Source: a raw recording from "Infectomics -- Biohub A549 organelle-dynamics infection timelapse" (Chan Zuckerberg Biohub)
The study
Live A549 human lung adenocarcinoma cells carrying fluorescent reporters are filmed on Mantis, a combined label-free and light-sheet microscope, with or without virus. With this marker the record lists an uninfected control (well B1, 9 fields) and dengue virus at MOI 5 (well B2, 9 fields).

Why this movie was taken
It is one control field from well B1, with no virus or vehicle added, for comparison with infected wells. It was not chosen for any event and may be uneventful. Top panel: fluorescence, green = H2B (nucleus), magenta = CAAX (plasma membrane). Bottom panel: label-free phase of the same field, one plane. No channel shown reports infection. 44 frames, 28.1 min apart, from 4 h to 24.13 h after the other wells were infected (taking the archive's 'hours post perturbation' as the first frame). 0.182 µm per pixel. Fluorescence is a projection that may not span the cells' whole depth, shown with gamma 0.7 and fixed contrast; the brightest parts can saturate. Bleaching, drift and focus are not corrected. Fields of one well can overlap, so they are not independent replicates.

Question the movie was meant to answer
How do the nuclei, plasma membranes and overall appearance of uninfected cells behave over about 20 h, as a baseline for infected wells?

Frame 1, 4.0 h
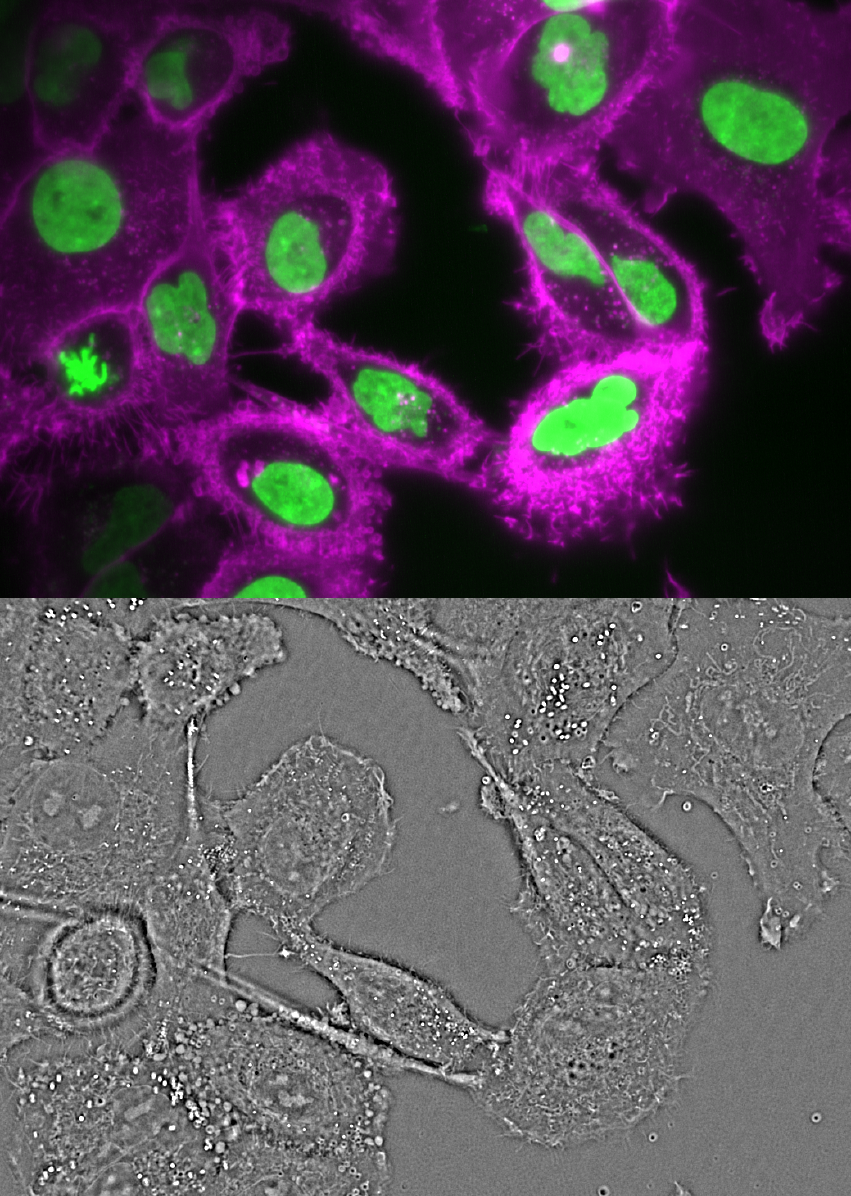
These A549 cells, a lung adenocarcinoma line with alveolar type II traits, form a patchy epithelial sheet with open substrate to spread into. H2B is built into nucleosomes, so its reporter follows chromatin through interphase and division. The lipid-anchored CAAX reporter marks the plasma membrane and some internal membranes that exchange with it. Phase adds nucleoli, refractile granules and cell edges. With no virus present, the field should show how much division, movement, nuclear shape change and death these cells produce on their own, the baseline for judging dengue wells.

The culture now looks healthy and is cycling. One cell at the left has rounded up in phase, and its H2B has condensed into a ragged cluster of chromosome arms, consistent with prometaphase before alignment. The rest are flat interphase cells, some with smooth oval nuclei and others with deeply lobed ones, so lobing here does not require infection. CAAX outlines fine protrusions at many margins and small internal puncta, probably endosomes. Two cells sharing a long, straight border may be recent sisters, though their division was not filmed. The brightest lobed nucleus probably reflects high reporter expression; it is saturated, so its chromatin texture cannot be judged. Refractile granules, possibly lipid droplets or lamellar bodies, vary between cells.

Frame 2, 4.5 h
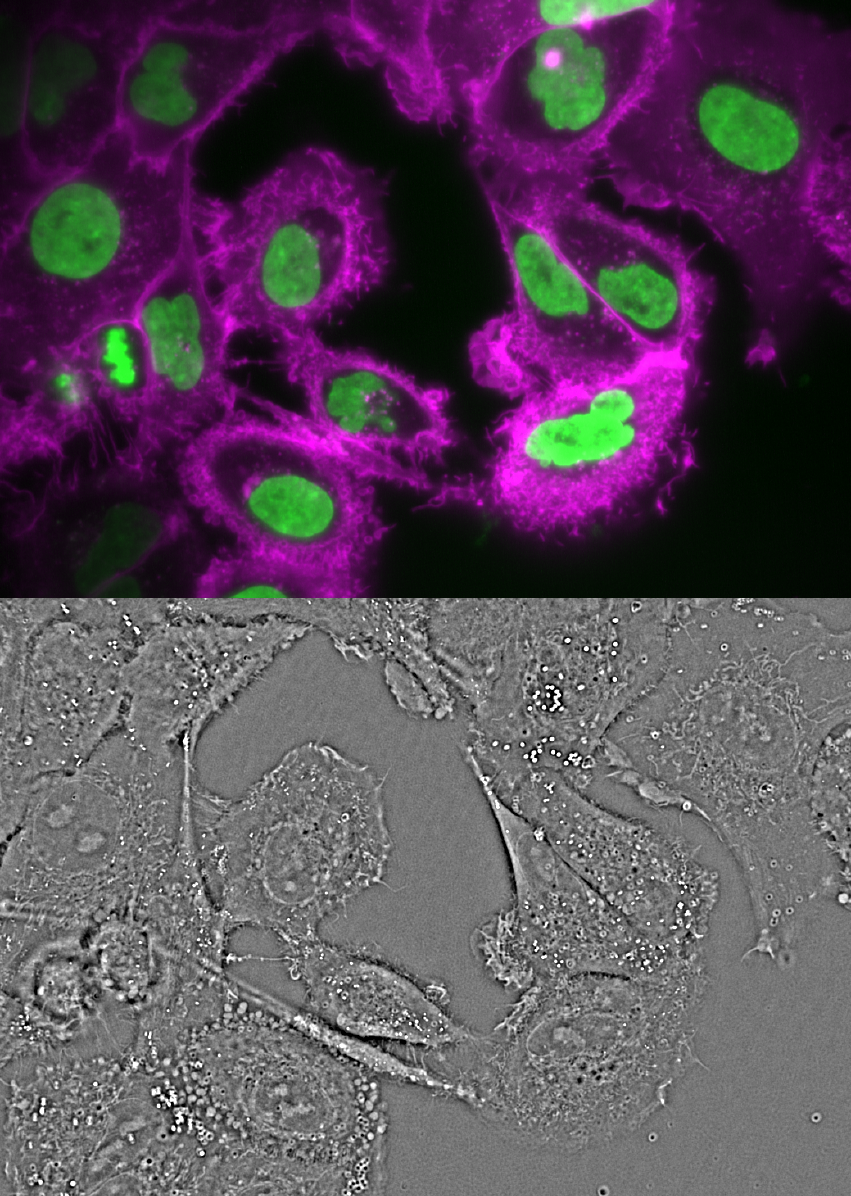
The mitotic cell at the left has gone from prometaphase through anaphase and into cytokinesis within this one 28 min interval, so metaphase and the separation of sister chromatids fell between frames. Phase now shows two small rounded daughters side by side. In one, H2B forms a compact bar of still-condensed chromatin enclosed by CAAX membrane. The other daughter's chromatin looks smaller, dimmer and blurred. It probably lies partly outside the imaged depth because the spindle was tilted, though unequal segregation or early damage cannot be excluded yet.

Elsewhere the cells are remodelling their edges. One of the paired cells has pushed a ruffled, CAAX-rich protrusion into the gap, probably driven by branched actin. The large cell at the right has drawn in its margin, leaving a thin, still-attached tail. In the central cell, CAAX puncta cluster where the nucleus is notched, perhaps a perinuclear endosome or Golgi region indenting it. The brightest nucleus now shows darker, probably nucleolar, areas.

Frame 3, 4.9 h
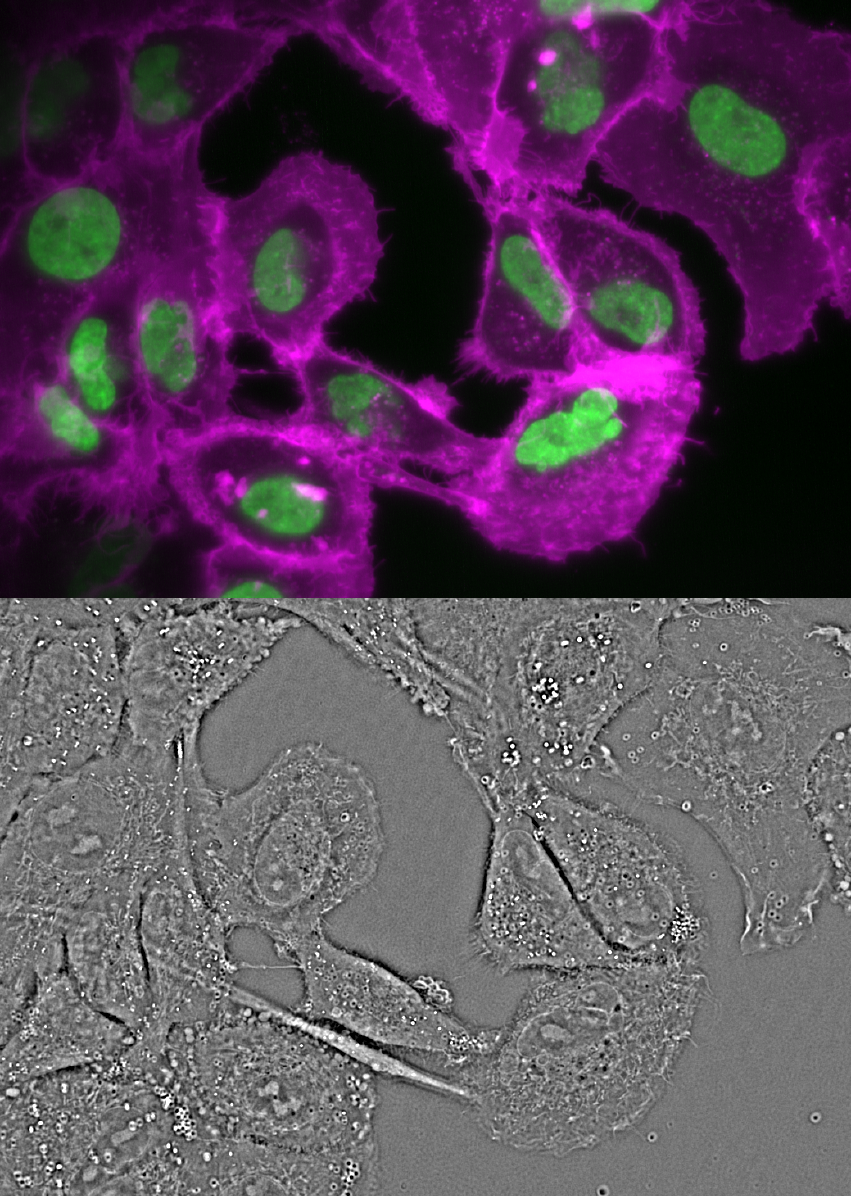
The division has produced two viable-looking daughters. Within 28 min both have flattened back into the sheet, and their chromatin has decondensed from compact masses into elongated interphase nuclei of similar size. Their nuclear envelopes have probably re-formed, although no envelope marker is shown. The nuclei's similar size makes the gross unequal segregation or early damage raised at 4.5 h unlikely; the dim daughter was probably just outside the imaged depth.

Elsewhere, cells keep replacing one protrusion with another. The paired cell has withdrawn its ruffle and now has a straighter margin with short spikes, while the large right-hand cell has widened its thin tail into a broad, ruffled lamella, so its earlier withdrawal was not lasting. The brightest cell spreads a smoother lamella, and CAAX strengthens along its contact with the pair, probably where membranes overlap. New CAAX patches beside and over the lower cell's nucleus could be endocytic compartments or surface folds; a depth shift may contribute, since CAAX now overlies several nuclei.

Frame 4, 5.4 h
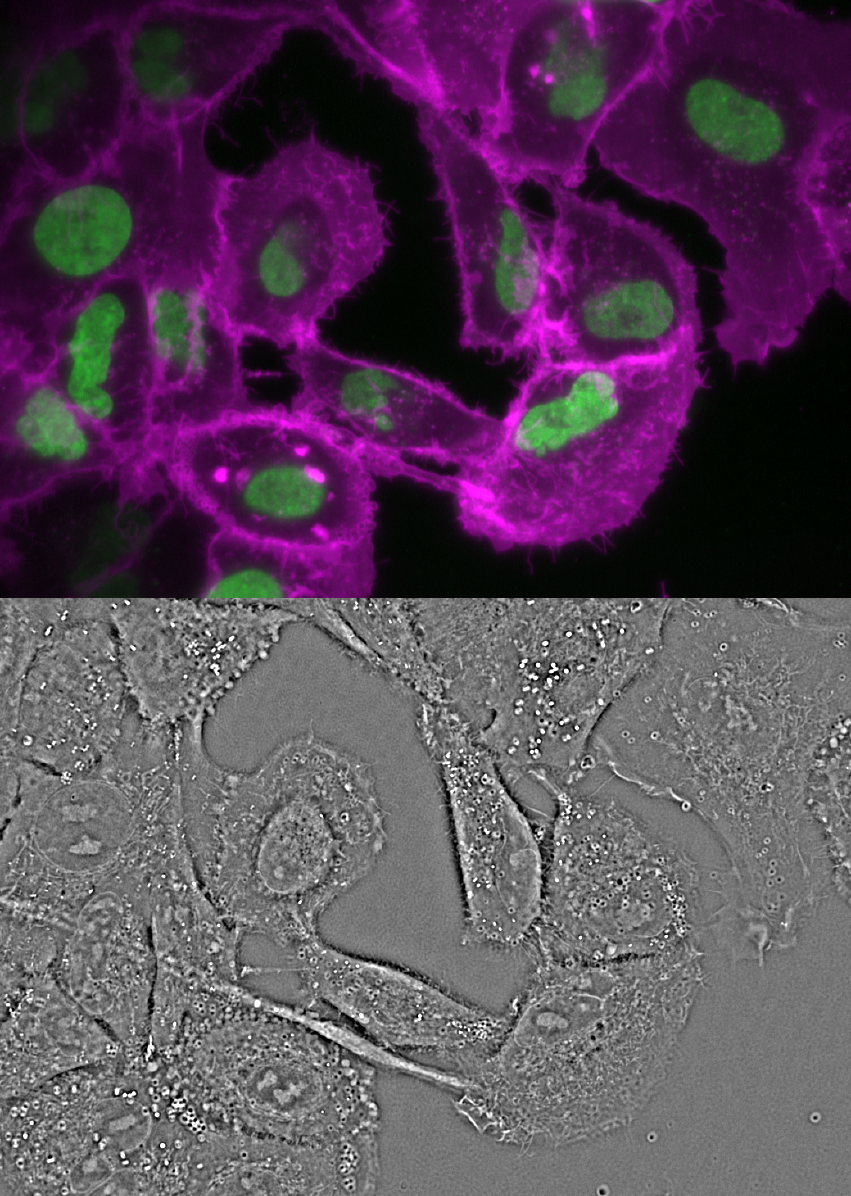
The paired cells are coming apart, although they stay tethered. The left one has narrowed and elongated into the gap, its nucleus turning and developing a waist, while their long straight border has opened into a cleft bridged by CAAX-rich strands. Actomyosin contraction and altered adhesion probably drive this. If they are sisters, separation would be ordinary post-mitotic dispersal. Below them, the broad CAAX band has thinned to a line, as expected if overlapping membranes slid apart, which supports the overlap suggested at 4.9 h.

The new daughters' nuclei have enlarged and become lobed or irregular, consistent with decondensation and nuclear import in early G1; uninfected cells can thus acquire irregular nuclei soon after division. In the lower cell, bright CAAX patches persist as rounded bodies around the nucleus, favouring internal compartments over surface folds. The crescent cell's H2B has partly faded, but phase still shows a complete oval nucleus, so this is probably an imaged-depth change, not chromatin loss.

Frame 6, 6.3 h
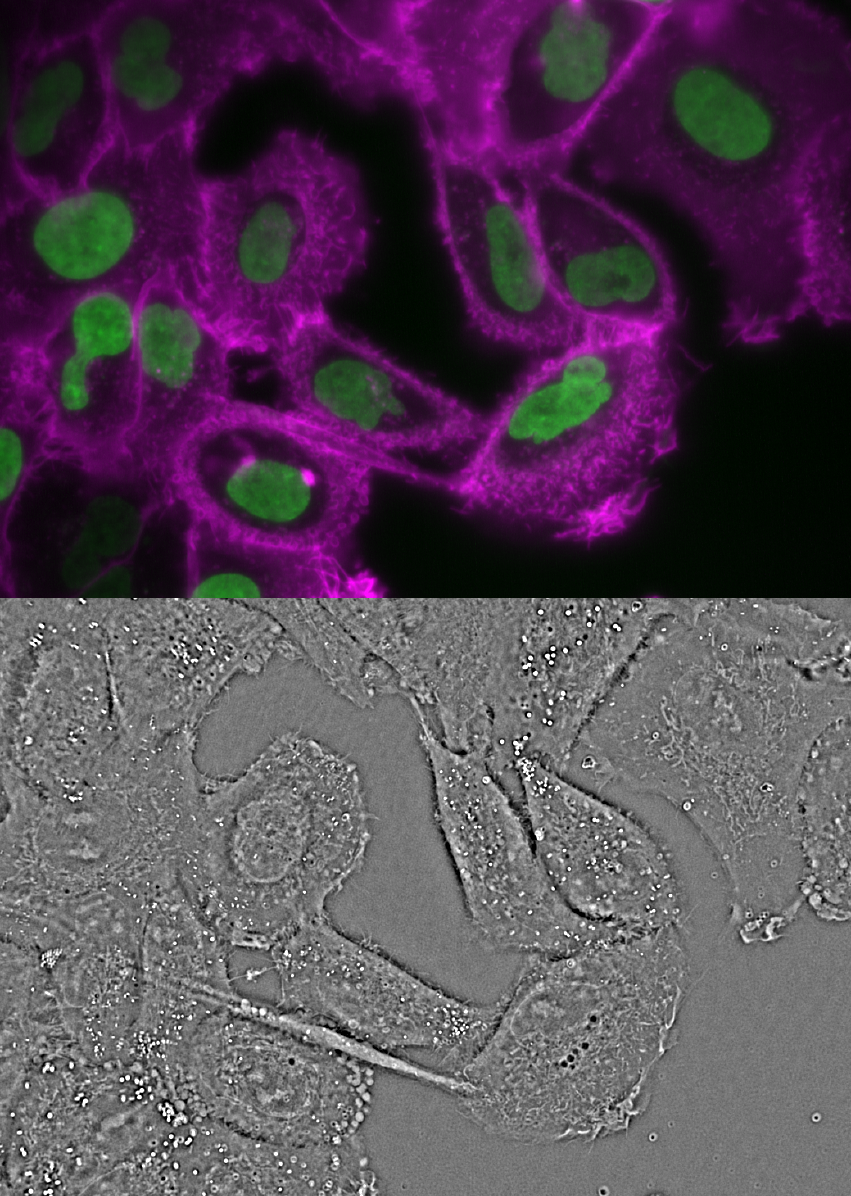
The paired cells have stayed together, so the separation described at 5.4 h was not lasting. The left cell first sent a CAAX-rich tip toward the brightly expressing cell below, then broadened against it and against its partner, replacing much of the bridged cleft with close apposition. This probably reflects renewed spreading and adhesion, though no junction marker shows whether contacts matured.

The upper daughter of the recent division has reshaped its new nucleus. By 5.9 h the nucleus has necked into a dumbbell, and at 6.3 h a narrow H2B neck still joins a large lobe to a small one. Its chromatin stays decondensed, so this is early G1 deformation rather than another mitosis; squeezing by the re-spreading cytoskeleton or uneven envelope re-formation could cause it. Its sister moves toward the field edge and out of view with an ovoid nucleus.

The brightly expressing cell swapped its smooth front for a compact ruffle, which then spread into finger-like CAAX folds, suggesting actin-driven protrusion that is not anchoring stably. The crescent cell's H2B again fills an oval, so chromatin was not lost. A depth shift may explain why fewer CAAX bodies remain visible in the lower cell, although clustering or fusion is possible. No new division or death is evident.

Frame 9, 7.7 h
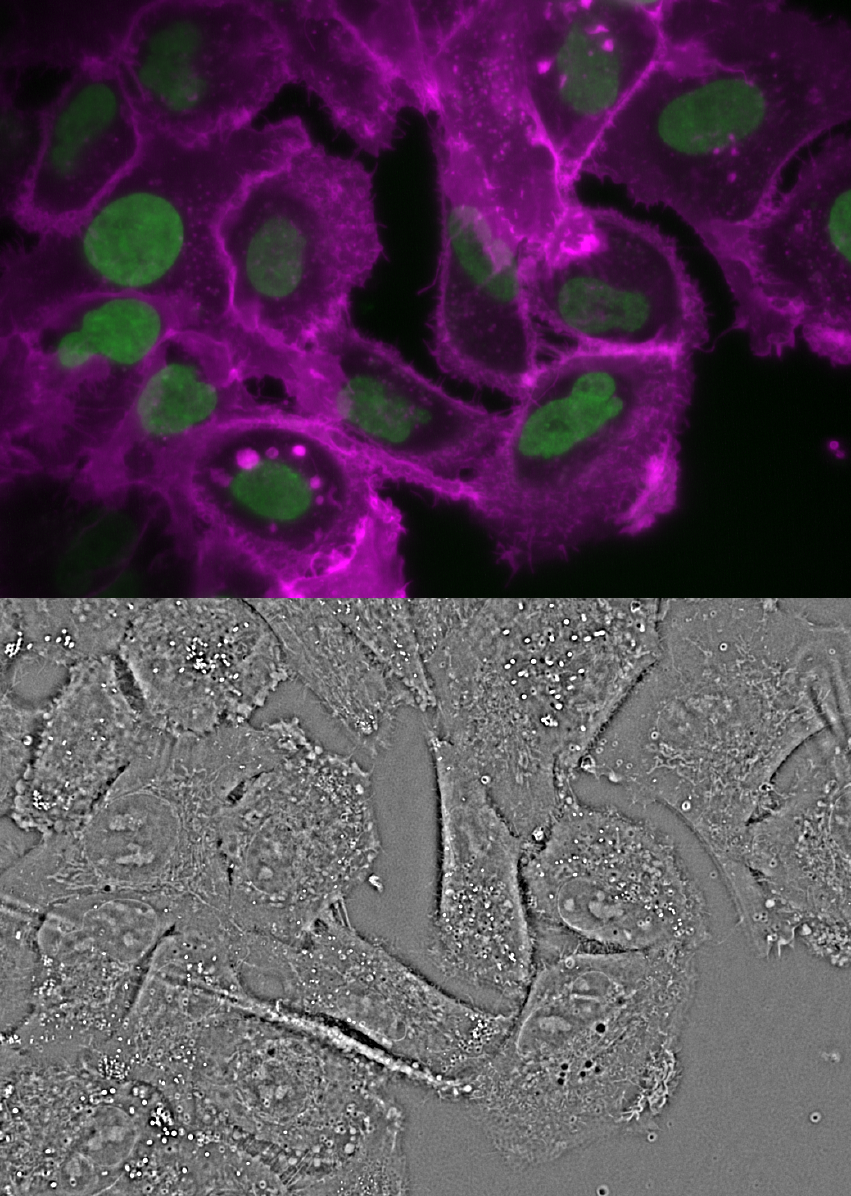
A cell from the upper sheet is advancing between the paired cells and partly over the left one. Its CAAX-rich sheet moves downward step by step, and by 7.7 h its spiky front overlies part of the left nucleus. The right partner meanwhile withdraws its pointed upper end and rounds its outline, and the lower cleft reopens with strands across it. The close apposition at 6.3 h was therefore temporary. Actin-driven spreading and contraction of weakly held edges probably explain this; the left cell's brief ruffle into the gap also disappears.

In the lower cell, CAAX bodies become more numerous, rounder and more dispersed around the nucleus, some ring-like. This favours vesicles such as macropinosomes or enlarged endosomes over the clustering or fusion considered earlier. Similar bodies appear in upper cells, so uninfected cells produce them, although a depth shift may reveal more.

The dumbbell nucleus shortens and its lobes draw together, showing that its constriction was reversible, not fragmentation. No division or death is evident.

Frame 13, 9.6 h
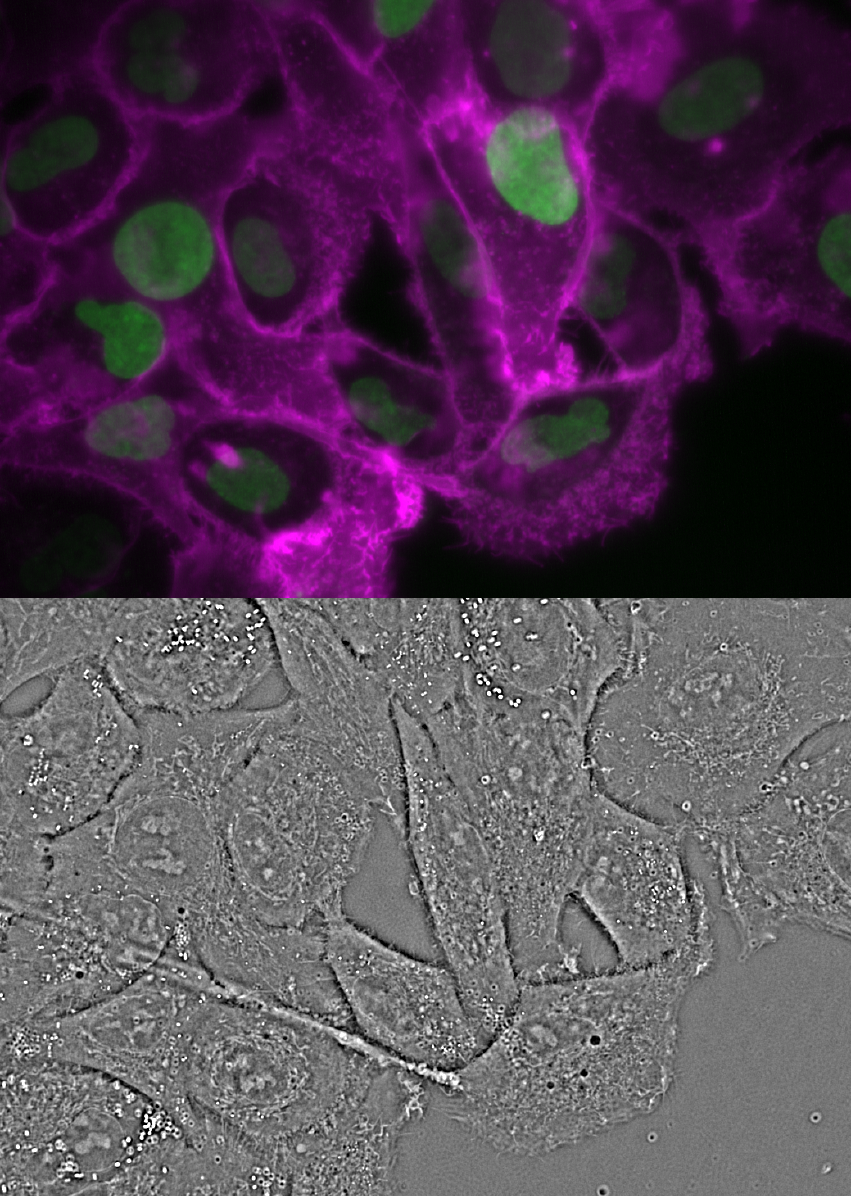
The cell invading from the upper sheet has now brought its body, not just its front, between the paired cells. Its CAAX-rich front first spreads over the right partner's nucleus, then pulls off it, narrows into a wedge through the cleft and ends in a ruffle against the lower cell. Its bright nucleus follows, overlapping the upper-middle cell's nucleus as it enters from above by 9.1 h and advancing about 12 µm in the next 28 min. This sequence of protrusion then nuclear translocation suggests directed migration, probably with actomyosin pulling or pushing the nucleus forward. The paired cells are separated but intact; the left lengthens beside the invader, and the right partner's nucleus is turned and waisted while the front lies over it. Their H2B fades in step with the undisturbed lower cell's, so bleaching rather than damage explains most of the loss.

Spreading neighbours have shrunk the upper-left and central gaps. The brightly expressing lower-right cell has replaced its ruffle with a broad, spiky lamella. In the lower cell, the CAAX bodies fall to one prominent elongated body, consistent with fusion or recycling, though focus may contribute. No division or death is evident.

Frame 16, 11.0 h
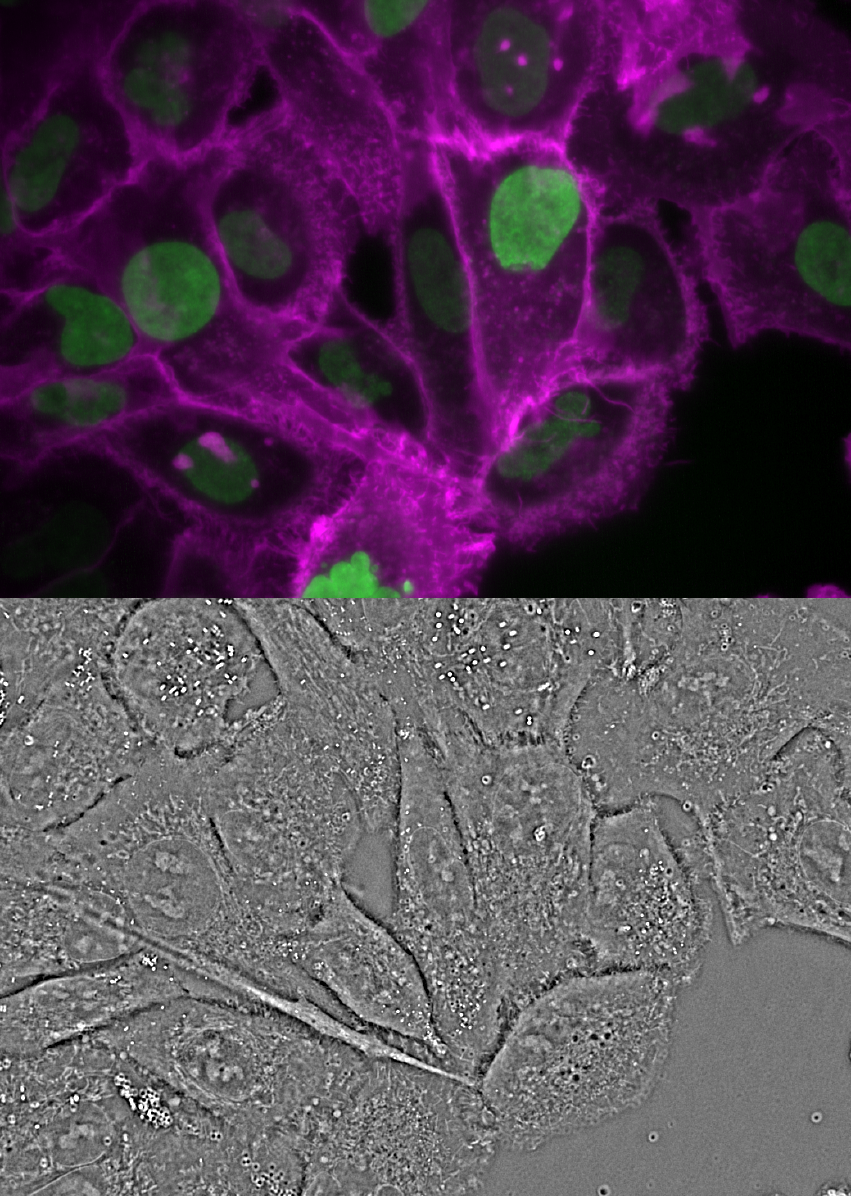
The invading cell is finishing its passage by pulling in its rear and settling among its neighbours. By 10.1 h its trailing edge has left a CAAX-rich border with spiky attachments below the upper sheet. Its front then widens, closing the lower cleft by 10.6 h. Its nucleus advances more slowly than before, probably as contacts ahead resist it. The left partner's nucleus again has a clear, smooth oval outline, so the passage did not leave it visibly deformed; its H2B stays faint, as in other nuclei that have lost signal steadily.

Below, a heavily CAAX-ridged cell brings a bright, many-lobed nucleus into view by 10.6 h. Phase shows it spread flat, which favours interphase over mitosis. Small H2B pieces on either side of it could be micronuclei or lobes joined outside the field.

In the lower cell, the CAAX bodies have become several again, so the fall to one was not lasting, and similar bodies newly dot the upper-middle cell. The upper-right cell carries two such bodies at the edge of its nucleus while a neighbour's CAAX-rich sheet slides over part of it; the H2B outline beneath stays a smooth oval, so the nucleus is overlain rather than indented. No division or death is evident.

